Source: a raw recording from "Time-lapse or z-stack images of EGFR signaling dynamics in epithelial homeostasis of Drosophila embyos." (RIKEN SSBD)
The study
The authors film living Drosophila embryos on an Olympus FV1000 confocal to ask how EGFR-ERK signalling and contact with the vitelline membrane (the envelope around the embryo) bear on epithelial integrity. Control and zygotic Egfr[f24] mutant embryos were filmed intact or after infrared laser wounding; other embryos carry an ERK sensor.

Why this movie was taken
It is one of several close-ups of Egfr[f24] mutants in different body regions (head, ventral head, ventral thorax); this one is the head. No wounding is mentioned for it. Starting stage was not recorded (about 10-11, inferred). Top: Par6-GFP (grey), marking apical epithelial junctions. Middle: Par6-GFP green, histone-RFP (chromatin) magenta. Both are maximum projections of 65 planes 0.5 µm apart, so depths are merged. Bottom: 1 µm thick x-z section along the horizontal centre line, coverslip side up. Smooth green surface haze is probably vitelline membrane autofluorescence. 0.187 µm/pixel; one frame every 3 min, 0-361 min (0 = first frame). Eighteen wholly black frames are missing files. Focus range was shifted during recording; contrast is fixed, with no bleaching or drift correction.

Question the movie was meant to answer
How do the head epithelium's junctions, cells and nuclei behave over about six hours in an embryo lacking zygotic Egfr function?

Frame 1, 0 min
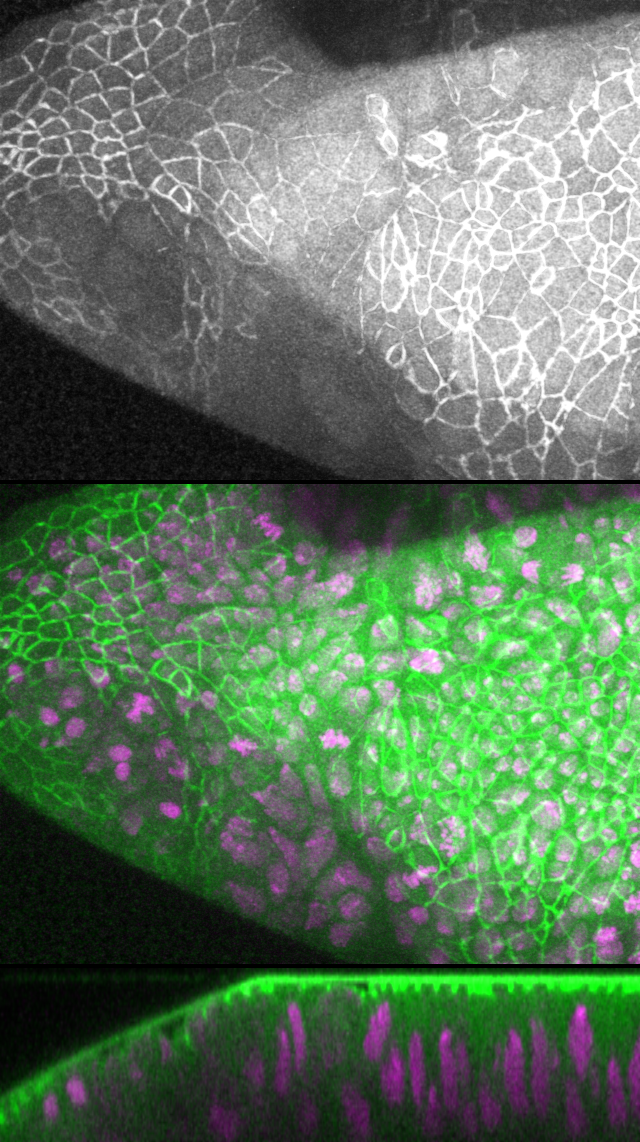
The head epidermis of this embryo is a single-layered epithelium still being built. Par6, part of the apical polarity complex, outlines each cell where junctions bind it to its neighbours, and histone-RFP shows the chromatin. Normally, EGF ligands activate EGFR and, through Ras, ERK; in the embryonic epidermis this signalling holds down the pro-apoptotic gene hid, and embryos homozygous for an amorphic Egfr allele show widespread cell death (PMC6231689). Without zygotic Egfr, the test is whether the sheet can keep its junctions while cells divide, die and head segments fold.

At the start the epithelium looks largely assembled. Par6 forms closed polygons in the two main fields of cells, and the x-z section shows tall nuclei standing upright below an apical surface lying close to the envelope, as expected of columnar cells. Many cells are proliferating: several have condensed, plate-like chromosomes, and a compact pair toward the anterior end is probably separating in anaphase. Narrow, aligned cells border the zone between the two fields, and in x-z a small gap opens under the envelope at that edge, so the sheet probably dips into a shallow groove there.

Par6 outlines are faint or missing over parts of that zone and an anterior patch, although nuclei are present. Sloping tissue, rounded dividing cells or weakened junctions could each explain this, so one frame cannot establish a mutant defect.

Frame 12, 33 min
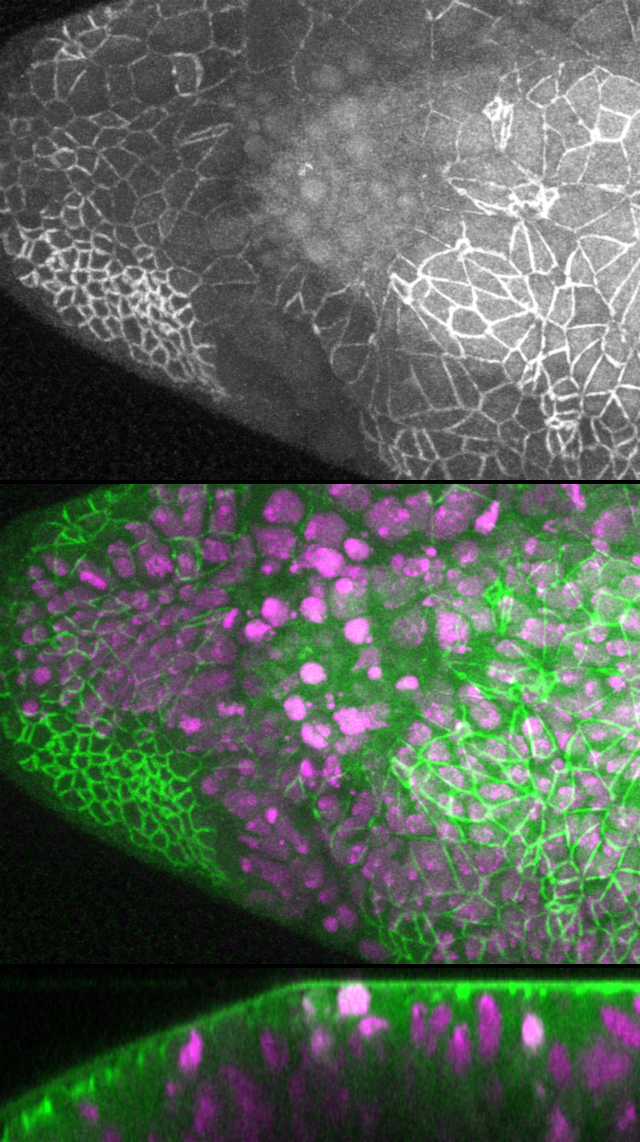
The head epithelium is breaking open between its two junction-rich fields, and cells there are probably dying. At first this zone carried thin but largely continuous Par6 polygons. From about 12 min enlarged, clumped nuclei gather there, and by 18-21 min the outlines have shrunk to fragments and bright specks. In x-z the failing edge is a shallow groove, with Par6 lining its floor a few micrometres below the envelope until 18 min. By 24 min rounded, GFP-containing material fills it and a compact, bright nucleus lies directly beneath the envelope, above the upright nuclei, suggesting apical extrusion at the groove. Slope may therefore have dimmed Par6 at first, but cannot explain the later loss: at 33 min almost no junctions remain among rounded cell bodies with compact, uniformly bright nuclei and small chromatin pieces, a pattern that fits apoptosis better than mitosis.

Missing EGFR-ERK survival signalling could be the cause, but which fails first, adhesion or survival, is unresolved. Posterior to the gap, cells keep closed junctions but many look broader or elongated, perhaps stretched as neighbours are lost. The whole tissue also shifts, carrying the small-celled anterior patch sideways, so some cells have changed position.

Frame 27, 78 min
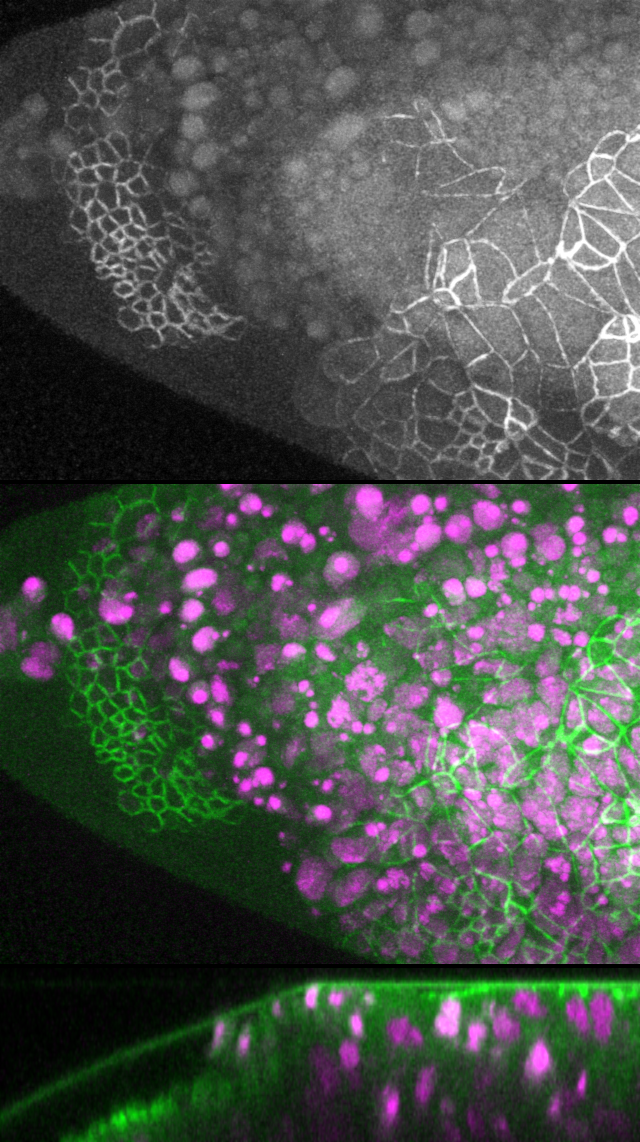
The gap is spreading by eroding its edges, and the anterior epithelium, now an island, is coming away from the envelope. Along the posterior margin, Par6 outlines are still mostly closed polygons at 42 min but open-ended strands by 48-54 min. By 78 min much of that field has lost its junctions, leaving large stretched cells, so its closed network was only temporary. Many nuclei near the fraying edge at 54 min still look uncondensed, hinting that junctions can fail before chromatin condenses, although merged depths may mix in deeper cells.

The anterior field detaches while its junctions still hold. A thin space under the envelope is clear in x-z at 57 min, and the field remains a broad, mostly closed network at 66-69 min, apart from one internal cleft. Over its posterior part, its Par6 layer then lies about 7 µm below the envelope at 69 min and 13 µm at 78 min, when only a crescent of small, closed cells is left in view. Compact, probably apoptotic nuclei line its posterior edge, and some occupy the new space above it, as expected of cells shed apically. Loss of anchorage to the neighbouring sheet, tension or collapse of the tissue beneath could have let it sink; the envelope stays at nearly the same depth in the stack, so this is not a focus shift.

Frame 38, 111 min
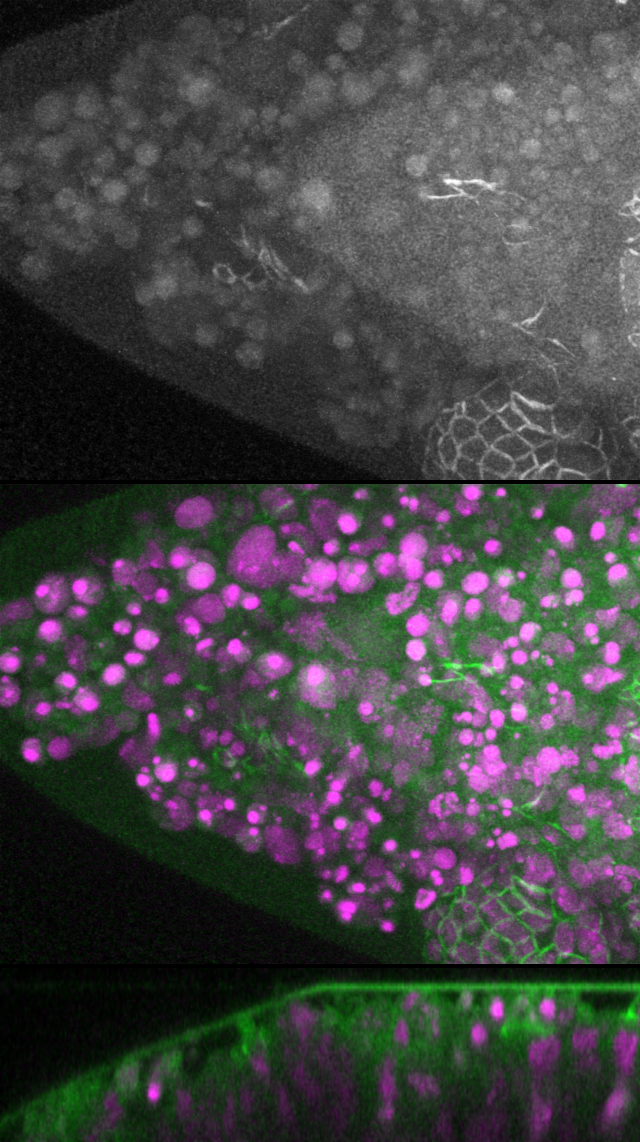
The head epithelium is disintegrating into loose cells, leaving a few islands whose junctions still hold. In the posterior field, strands of stretched cells break progressively from 90 min, and by 111 min only short, thick Par6 bars remain, perhaps junctions that recoiled once neighbours let go. Next to them, a patch of small cells keeps closed polygons and rounds into a separate cluster, so loss of zygotic Egfr does not dissolve every junction at once. Local tension, cell identity or maternal product might explain the difference.

The anterior island shrinks to almost nothing by 90 min, yet a short chain of closed cells is visible again at 99 min. The island really moved: in x-z its Par6 layer is about 16 µm below the envelope at 87 min, close to the floor of the imaged depth, and has risen to within about 6 µm at 99 min, while the envelope itself stays put. Sinking, not junction loss alone, therefore hid much of it, and its later fragmentation is the better evidence of breakdown: by 111 min only fragments and a small ring are visible.

Rounded cells with compact nuclei now occupy much of the anterior space, reaching close under the envelope in x-z. Some large bodies enclose a bright chromatin ball, possibly phagocytes with engulfed corpses, or dying cells themselves.

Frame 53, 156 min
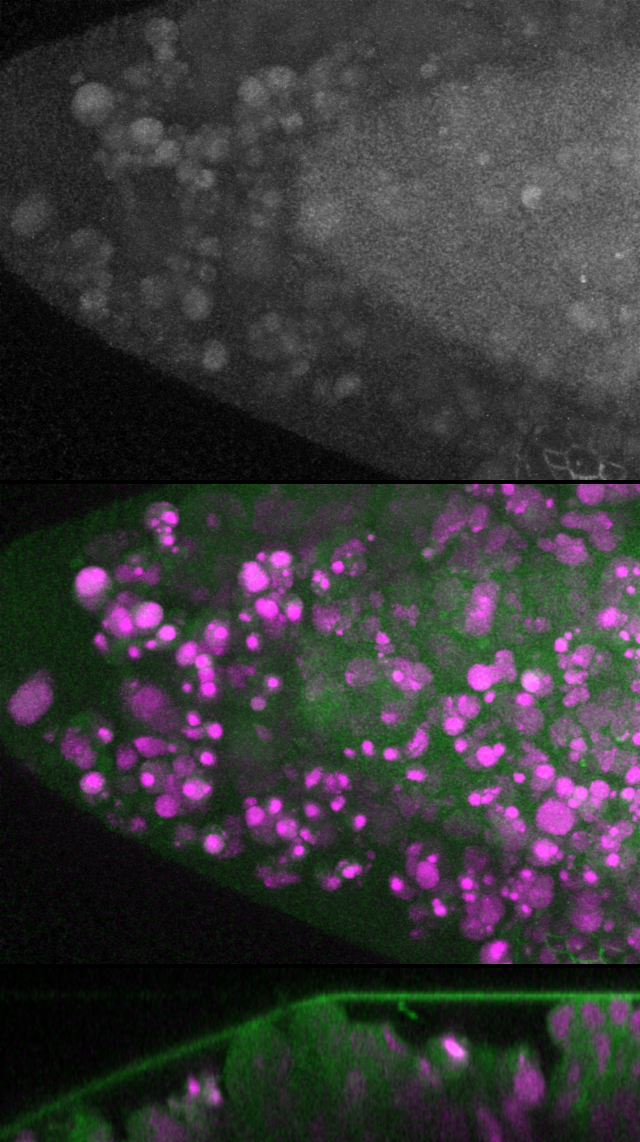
The head epidermis has now lost nearly all of its junctions in view, leaving dying cells and deeper tissue beneath the envelope. The last posterior strand curls into a loop by 120 min, draws into thick, bright Par6 bars by 132 min and is gone by 150 min. That sequence fits junction remnants contracting, probably under actomyosin tension, before they are dismantled. The anterior fragments fade over the same period. The small-celled cluster moves toward the edge of the field, so its shrinkage to a few closed cells partly reflects displacement, and its survival outside is unknown.

Loose bodies thin out anteriorly, and many compact chromatin balls now sit in groups, several apparently within one rounded body. This strengthens the phagocyte reading, since fly macrophages carry multiple corpses, though one fragmenting nucleus could look similar. In x-z, tissue still reaches the envelope at 150 min, but by 156 min a cavity separates them, holding a bright nucleus. Debris removal, retraction or drift of the section line could have opened it.

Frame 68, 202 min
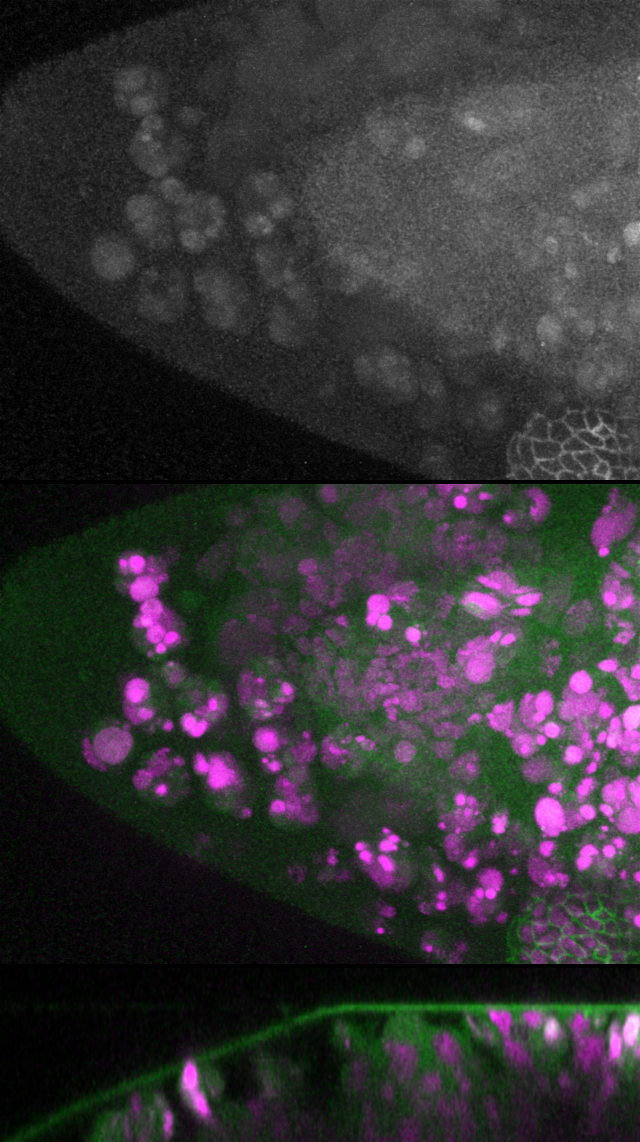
The dead head tissue is now being packed into fewer, larger cells, most likely macrophages clearing it. At 156 min many chromatin balls still lay loose. They crowd together anteriorly by 168-187 min, and by 202 min about a dozen well-separated, rounded bodies roughly 10 µm across remain there, most holding several chromatin balls of unequal size among Par6-GFP-containing, vesicle-like compartments. Repeated engulfment fits this better than one nucleus fragmenting, and in normal fly embryos the first macrophages leaving the head meet dense corpses and can carry seven or more (PMC7612538). No uptake is seen directly, and corpses could simply clump. Clearance would not need the lost epithelium to recover, and no junctions re-form across the gap.

The small-celled cluster persists: a rim of junctions, reduced to short arcs around 168 min, stays at the edge of the field through the interval, and from about 187 min more of it slides into view with closed Par6 polygons and even, uncondensed nuclei. Its apparent growth is mostly displacement, so junctions can last here for hours without zygotic Egfr.

Small, crowded nuclei, possibly brain, now show centrally. The imaged depth has moved outward by about 2 µm, so they were probably exposed by loss of the overlying corpses or rising tissue, not by focusing deeper. The x-z cavity narrows as tissue with bright nuclei again reaches the envelope.

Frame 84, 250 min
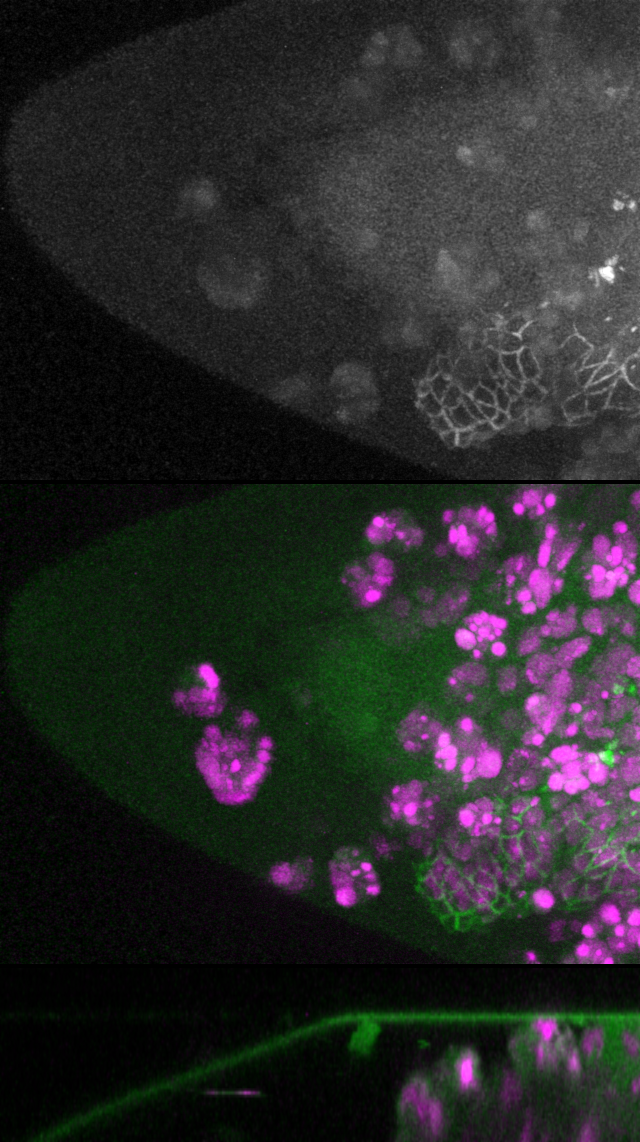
The head interior is emptying, partly in one abrupt step, while a surviving epithelial patch moves forward along the flank. By 220 min the central tissue ends in a steep front behind a cavity. Between 229 and 232 min a GFP-rich lobe that still touched the envelope drops away, leaving a small scrap hanging there; the tissue front steps back by roughly 20 µm, the crowded, brain-like nuclei largely disappear, and about seven corpse-laden bodies in front of it dwindle to one. The imaged depth hardly changes across that step, so refocusing cannot explain it. Tearing, collapse or a surge of fluid could; the trigger is not visible.

Such sudden loss means that falling numbers of anterior bodies are mostly removal from view, not digestion. Some look striped or elongated from 229 min, and at 250 min one appears in x-z as a thin chromatin streak, as expected if bodies moved while the stack was being taken. They could be crawling, but at least some are probably drifting, so the macrophage identity stays probable. The view near the tip also becomes slightly shallower, hiding deeper bodies.

The small-celled patch is already a rounded dome with many closed Par6 polygons around uncondensed nuclei at 229-241 min, and by 250 min a second network lies posterior to it. Both largely entered by displacement. They show that junction loss is regional, with no sign yet of the gap resealing.

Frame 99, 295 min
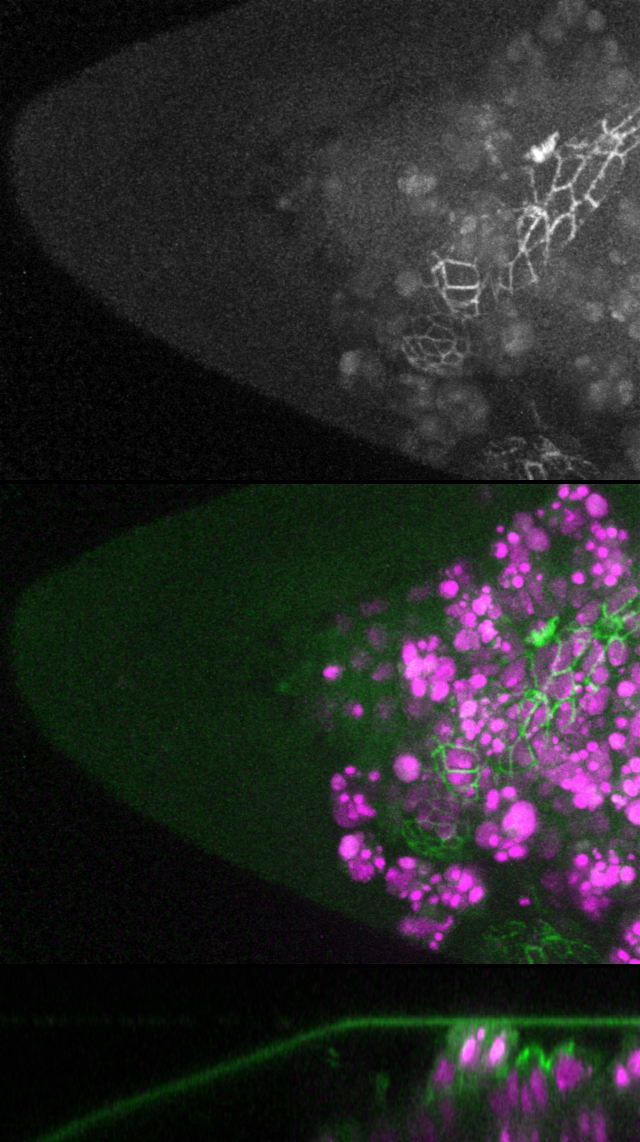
The surviving epithelium stays rounded in small islands, while a larger sheet beside it is stretched and fraying. The small-celled patch looks broken at 259-271 min, but by 280-289 min it is a dome with closed Par6 polygons on its outer face. The envelope keeps its depth in the stack meanwhile, so tilt, sinking or overlying debris, not refocusing, probably hid it. Contracting junctions at free edges could curl such islands, and in x-z Par6 runs as a buried line with nuclei on both sides at 274-283 min, as a folded sheet would show. Compact, bright Par6 clumps persist beside the sheet, perhaps junctions already collapsed by contraction. A posterior strip of larger, elongated cells slides in and at 289 min reaches the dome through thin strands. By 295 min a gap separates them, with open-ended strands and a small ring of closed cells, suggesting the bridge tore, though sinking could mimic this.

In x-z at 295 min, Par6 still caps upright nuclei, so apical-basal order persists locally. Bright chromatin lies above it, beneath the envelope: corpses or corpse-laden cells are probably outside the sheet, through extrusion or leakage from the gap. One free body is smeared into a long streak at 289 min, strengthening the view that some drift in fluid. The wound does not visibly reseal.

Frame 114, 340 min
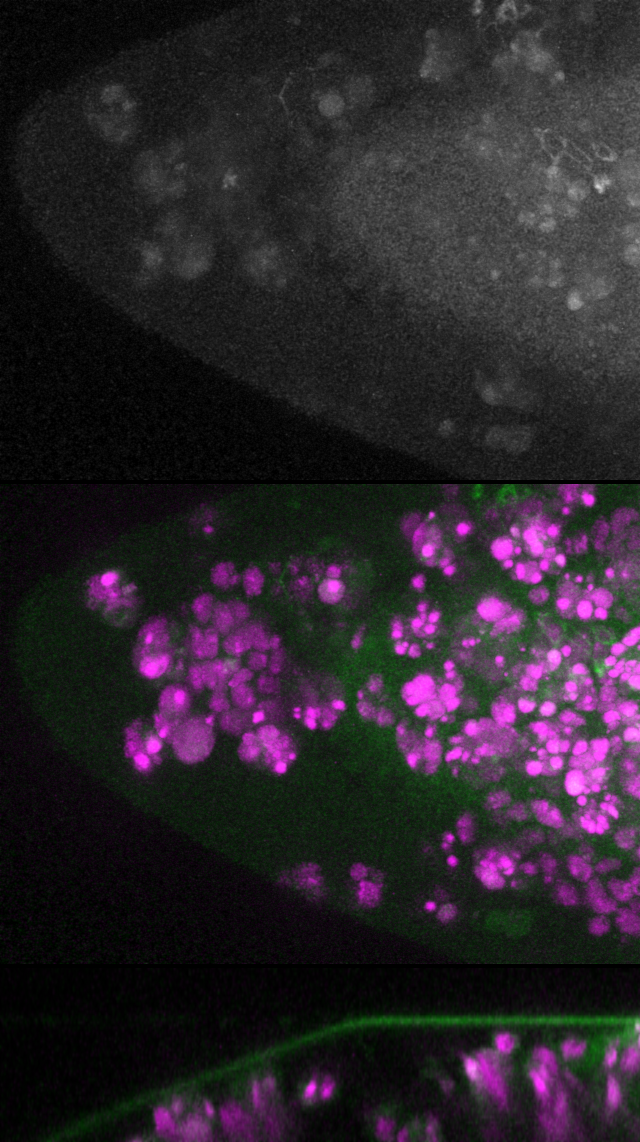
The torn head tissue is moving as loosely joined pieces: its surviving epithelial islands slide sideways across the head while cells and debris refill the anterior space. At 301-310 min the small ring lies against the dome and close to the frayed strip again, so my suggestion that a bridge tore at 295 min is weakened. A second dome enters from the flank, joined to the first by Par6 strands at 322-328 min. It moves about 1.7 µm per minute between 319 and 331 min, with the first dome ahead of it, as if the whole mass were rolling.

The second dome reaches the middle by 331 min with closed, bright Par6 polygons, shrinks to part of a net by 334 min and leaves only faint scraps at 337-340 min. It was still well inside the field, so it did not simply slide out of view; the Par6 at the opposite flank belongs to the piece that travelled ahead. The dome may have rolled face-down or sunk, or its junctions may have come apart, faster than the tens of minutes seen earlier. The frames do not decide between these.

Corpse-laden bodies spread toward the anterior tip mainly after 319 min, joined by a cluster of evenly sized, uncondensed nuclei, possibly detached brain or epidermis. In x-z, nuclei again underlie the sloping envelope, so the earlier emptying was reversible, not steady collapse. Fluid flow or body movement could drive this; no resealing is visible.

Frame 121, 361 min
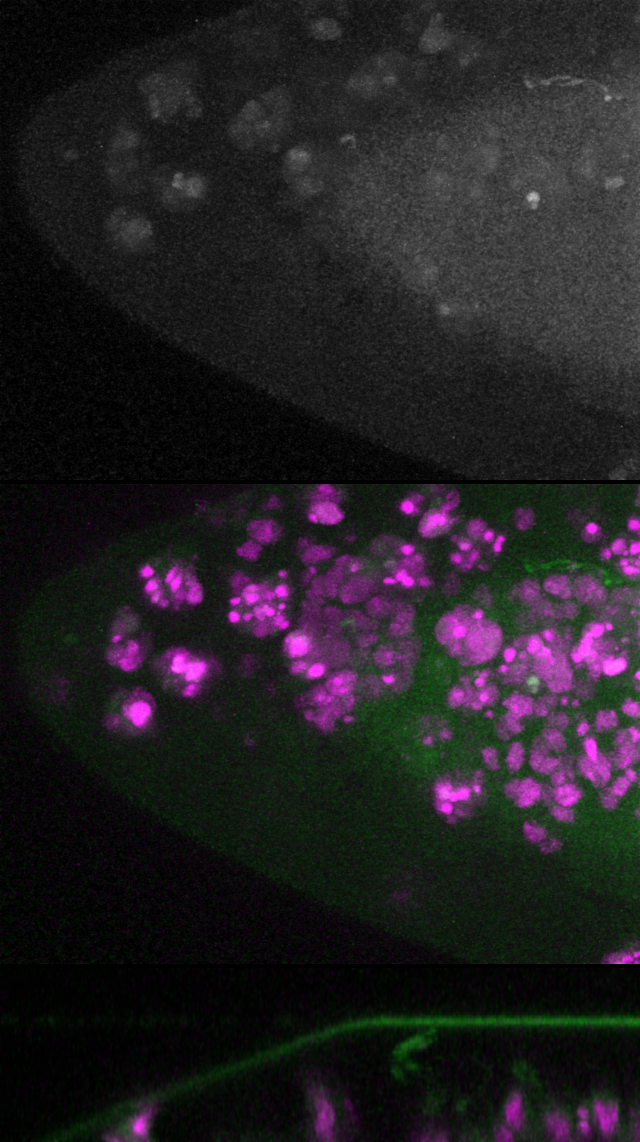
The head ends the recording as separated tissue fragments, with no continuous epidermis in view. At 343 min the flank still carries closed Par6 polygons beside a contracted, bright knot of junctions. Both are gone by 349 min, and only a thin strand is visible at 361 min; such rapid loss could be displacement, turning edge-on or tearing. In x-z, nuclei reach the envelope at 349 min but lie below a cavity by 361 min, with only a curled, nucleus-free Par6-GFP or autofluorescent shred above, possibly membrane debris.

The cluster of uncondensed nuclei travels posteriorly as a unit, carrying a small Par6 spot or ring near its centre. It may be an epithelial remnant closed around its apical faces, making loose brain less likely. Corpse-laden bodies persist anteriorly, so clearance is incomplete.

Junction failure, probable cell death and regional survival fit reduced EGFR-ERK support, but this movie alone cannot show which failed first. No resealing was seen.

